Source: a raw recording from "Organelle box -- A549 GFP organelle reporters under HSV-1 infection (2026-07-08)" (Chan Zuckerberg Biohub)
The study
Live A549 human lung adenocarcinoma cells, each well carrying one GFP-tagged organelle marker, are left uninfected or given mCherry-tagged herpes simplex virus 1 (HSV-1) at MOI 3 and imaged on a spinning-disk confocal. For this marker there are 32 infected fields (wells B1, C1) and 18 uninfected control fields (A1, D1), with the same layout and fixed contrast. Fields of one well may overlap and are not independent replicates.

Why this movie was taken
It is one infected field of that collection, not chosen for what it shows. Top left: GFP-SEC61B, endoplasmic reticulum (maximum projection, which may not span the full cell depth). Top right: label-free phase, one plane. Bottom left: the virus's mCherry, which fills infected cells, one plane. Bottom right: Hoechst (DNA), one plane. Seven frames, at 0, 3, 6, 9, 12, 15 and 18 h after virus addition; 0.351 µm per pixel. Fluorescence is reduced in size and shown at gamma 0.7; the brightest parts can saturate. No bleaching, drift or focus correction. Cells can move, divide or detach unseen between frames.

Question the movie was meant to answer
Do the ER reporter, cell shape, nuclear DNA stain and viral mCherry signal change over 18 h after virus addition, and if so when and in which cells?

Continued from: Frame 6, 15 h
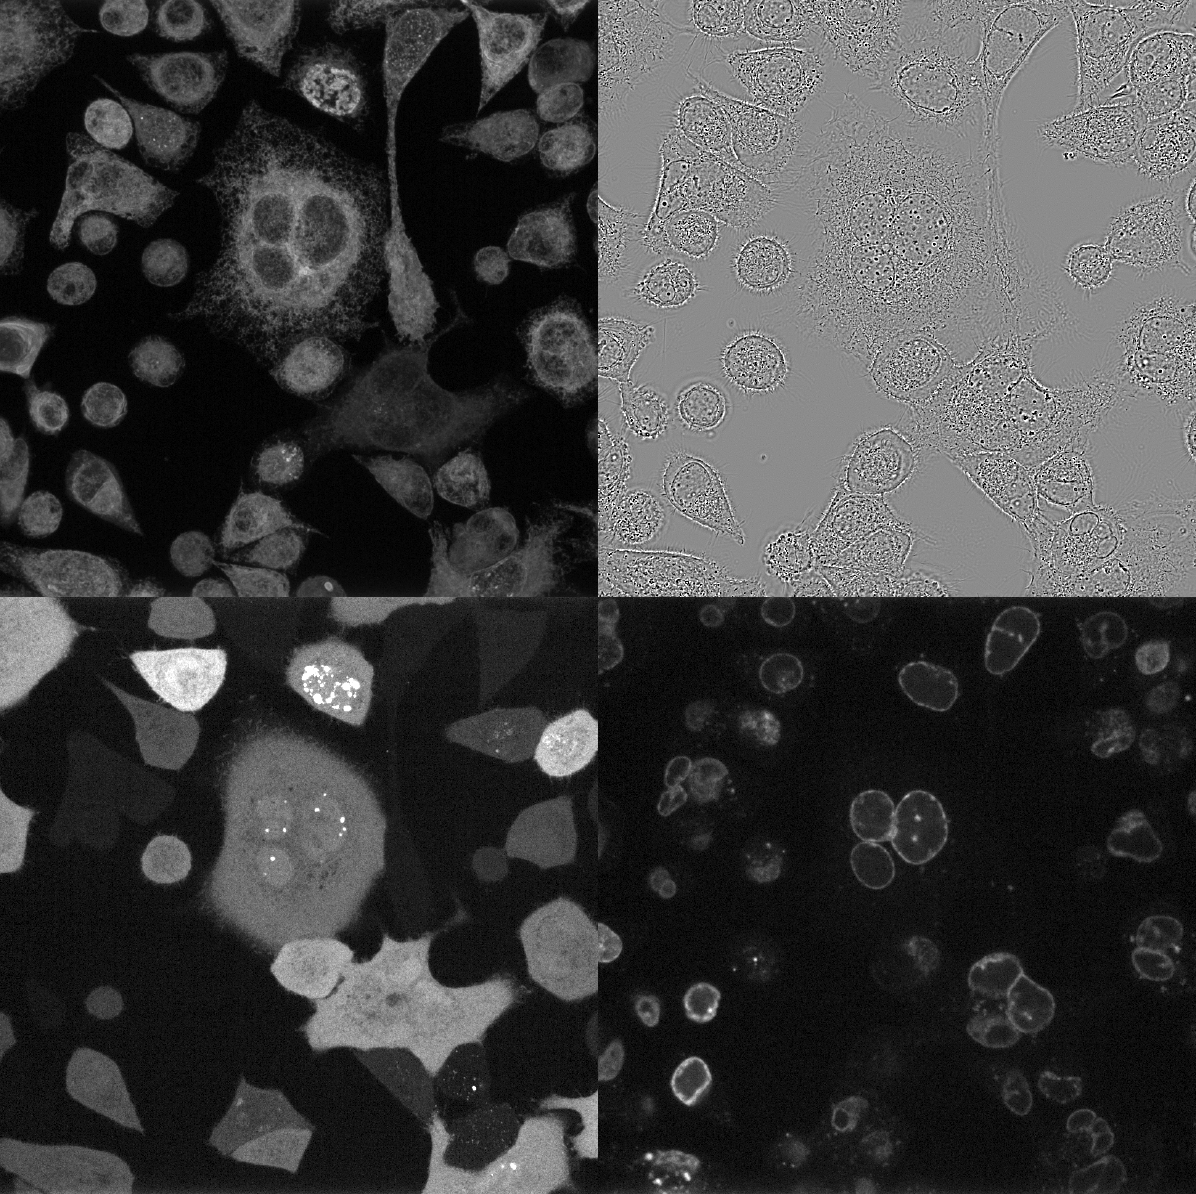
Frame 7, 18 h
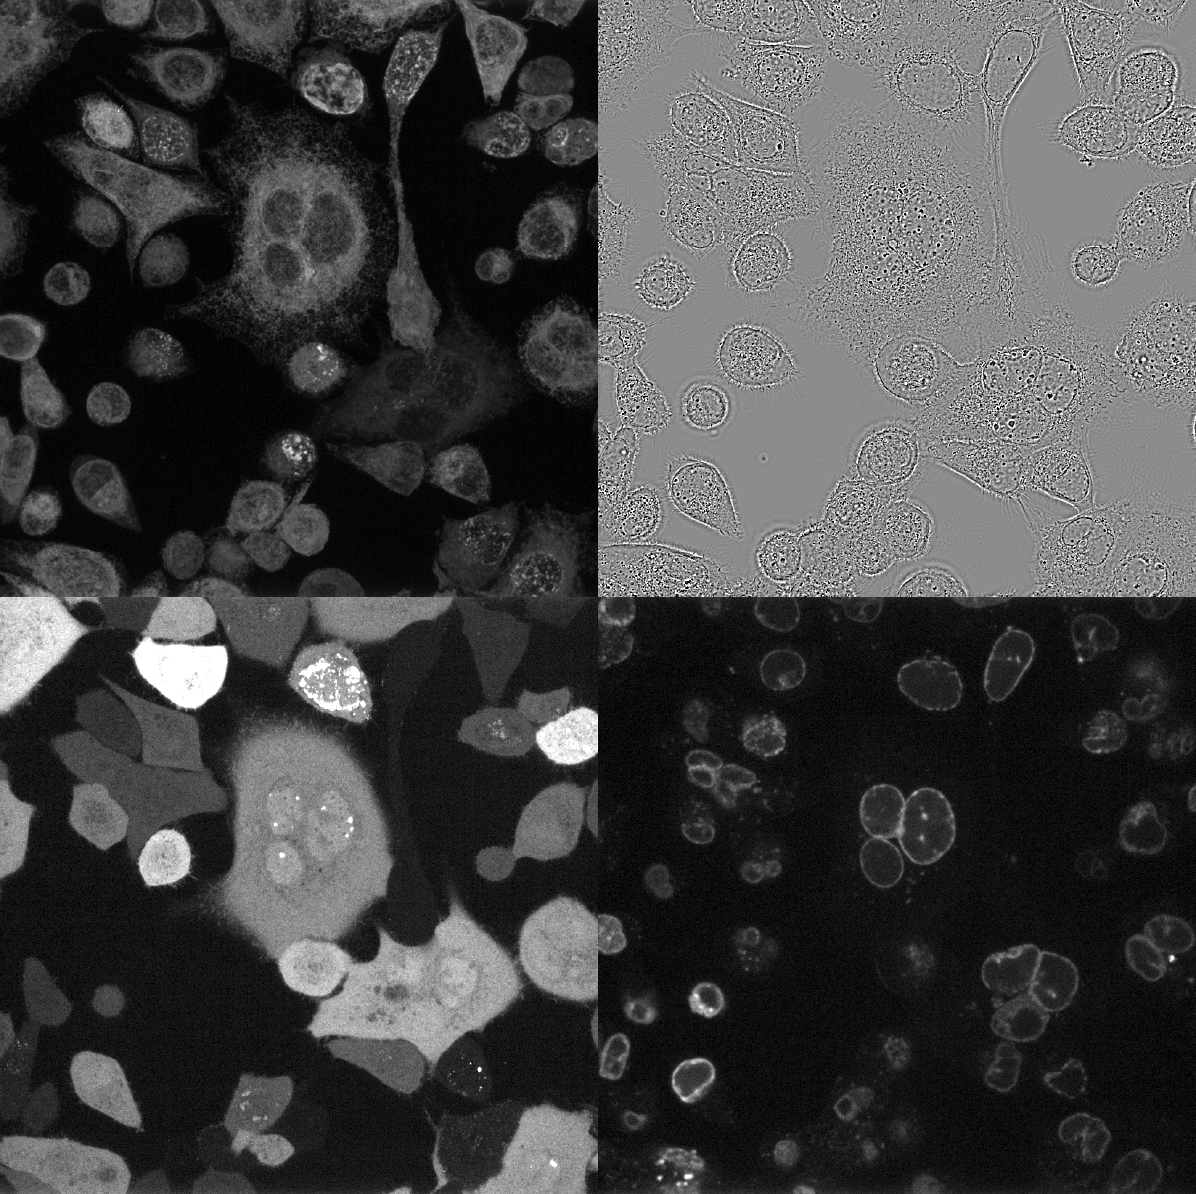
Infection now reaches a late-looking stage in more cells, with SEC61B membrane clumping around nuclei. Bright ER puncta, earlier limited to a few cells, now cover the nuclei of the elongated cell, a small cell near the trinucleate one and several others, about ten in all. Uninfected fields at 18 h keep smooth perinuclear ER and textured nuclei, so this pattern belongs to the virus-treated wells. Folding or thickening of the nuclear envelope and adjoining ER could explain it. In other work, HSV-1 egress remodels these membranes, but the projection cannot place the puncta inside nuclei. The elongated cell remains barely mCherry-positive and two small punctate cells are at background, so bleed-through from the viral reporter is unlikely and ER remodelling does not simply track its level.

The trinucleate cell accumulates more mCherry in its nuclei, with foci largely in place, while its ER remains lacy outside and its chromatin rims persist. The top cell's foci multiply and merge into patches along one nuclear edge. A long-rounded cell brightens strongly while the flat, probably fused cell beside it brightens and respreads, so shape still does not predict expression. Most cells remain attached, and I see no clear new fusion or widespread lysis since 15 h.

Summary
HSV-1 delivers its genome to the nucleus and, in other work, replicates it in compartments that displace host chromatin and later enlarge the nucleus (PMC6832731), while the ER makes viral glycoproteins. GFP-SEC61B follows that ER and the nuclear envelope continuous with it. At 0–3 h most A549 cells were spread, with textured chromatin and no detectable mCherry; one pair was probably finishing division. By 6 h many had contracted or rounded, and two cells carried the first trace of mCherry. By 9 h several expressed it clearly, a GFP-poor binucleate cell, one of those first two, had apparently fused with a GFP-rich neighbour, and the large trinucleate cell had respread. From 12 to 18 h viral expression spread and intensified unevenly. Infected nuclei took on pale interiors with Hoechst-bright rims, as expected if replication compartments expand, and mCherry foci appeared in some. A second fusion probably occurred by 15 h. The ER stayed lacy around the trinucleate cell, but SEC61B gathered into bright clumps over other nuclei, first in one cell at 12 h and in about ten by 18 h. Most cells were still attached.

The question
Yes, all four readouts change. Shape changes first and most widely, at 6 h. mCherry is barely detectable in two cells at 6 h, clear in several at 9 h, and widespread but unequal at 15–18 h. Hoechst rims start at 6–9 h in the earliest expressers and the elongated cell and are common by 15 h. SEC61B clumps appear from 12 h and are commonest at 18 h. In three uninfected fields examined, cells kept spreading (GFP-covered area rose from 43–78% to 87–98% over 18 h, against 76% to 57% here), mCherry stayed at background, and neither widespread rounding, rims nor perinuclear ER clumps developed. Two other infected fields, one from another well, contracted by 6 h and developed rims and clumps by 18 h. This ties contraction, rims and clumps to virus addition, although fields of one well are not independent and mock handling is unspecified. Overall dimming of Hoechst is not a viral effect, since uninfected nuclei also dim. Three-hour gaps and single planes limit tracking of small round cells.

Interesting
1. Fusion joined unequal partners (6–9 h). The binucleate cell was already faintly mCherry-positive and its GFP-rich partner was not; afterwards three nuclei shared SEC61B of intermediate brightness, yet a positive neighbour stayed separate. Fusion may need particular surface glycoprotein levels or contacts. Confidence is fairly high for this fusion, moderate for the second at 12–15 h, low for cause. Test with faster imaging, a membrane marker and gB- or gD-blocking antibodies.

2. Some cells with little or no mCherry have ER puncta at 18 h, and the elongated cell also has chromatin rims. Since uninfected fields lack both, infection may advance with weak reporter expression. Confidence is high for the mismatch, moderate for this explanation. Stain for ICP4, ICP8 and a late protein, with confocal stacks or electron microscopy.

3. Contraction at 6 h outran the reporter, and the trinucleate cell reversed it by 9 h while many small cells stayed round. Contractility may rise transiently, with adhesion deciding recovery. Confidence is high that contraction accompanies virus addition, low for whether entry, viral proteins or the inoculum causes it. Compare mock, UV-inactivated virus and ROCK inhibition.

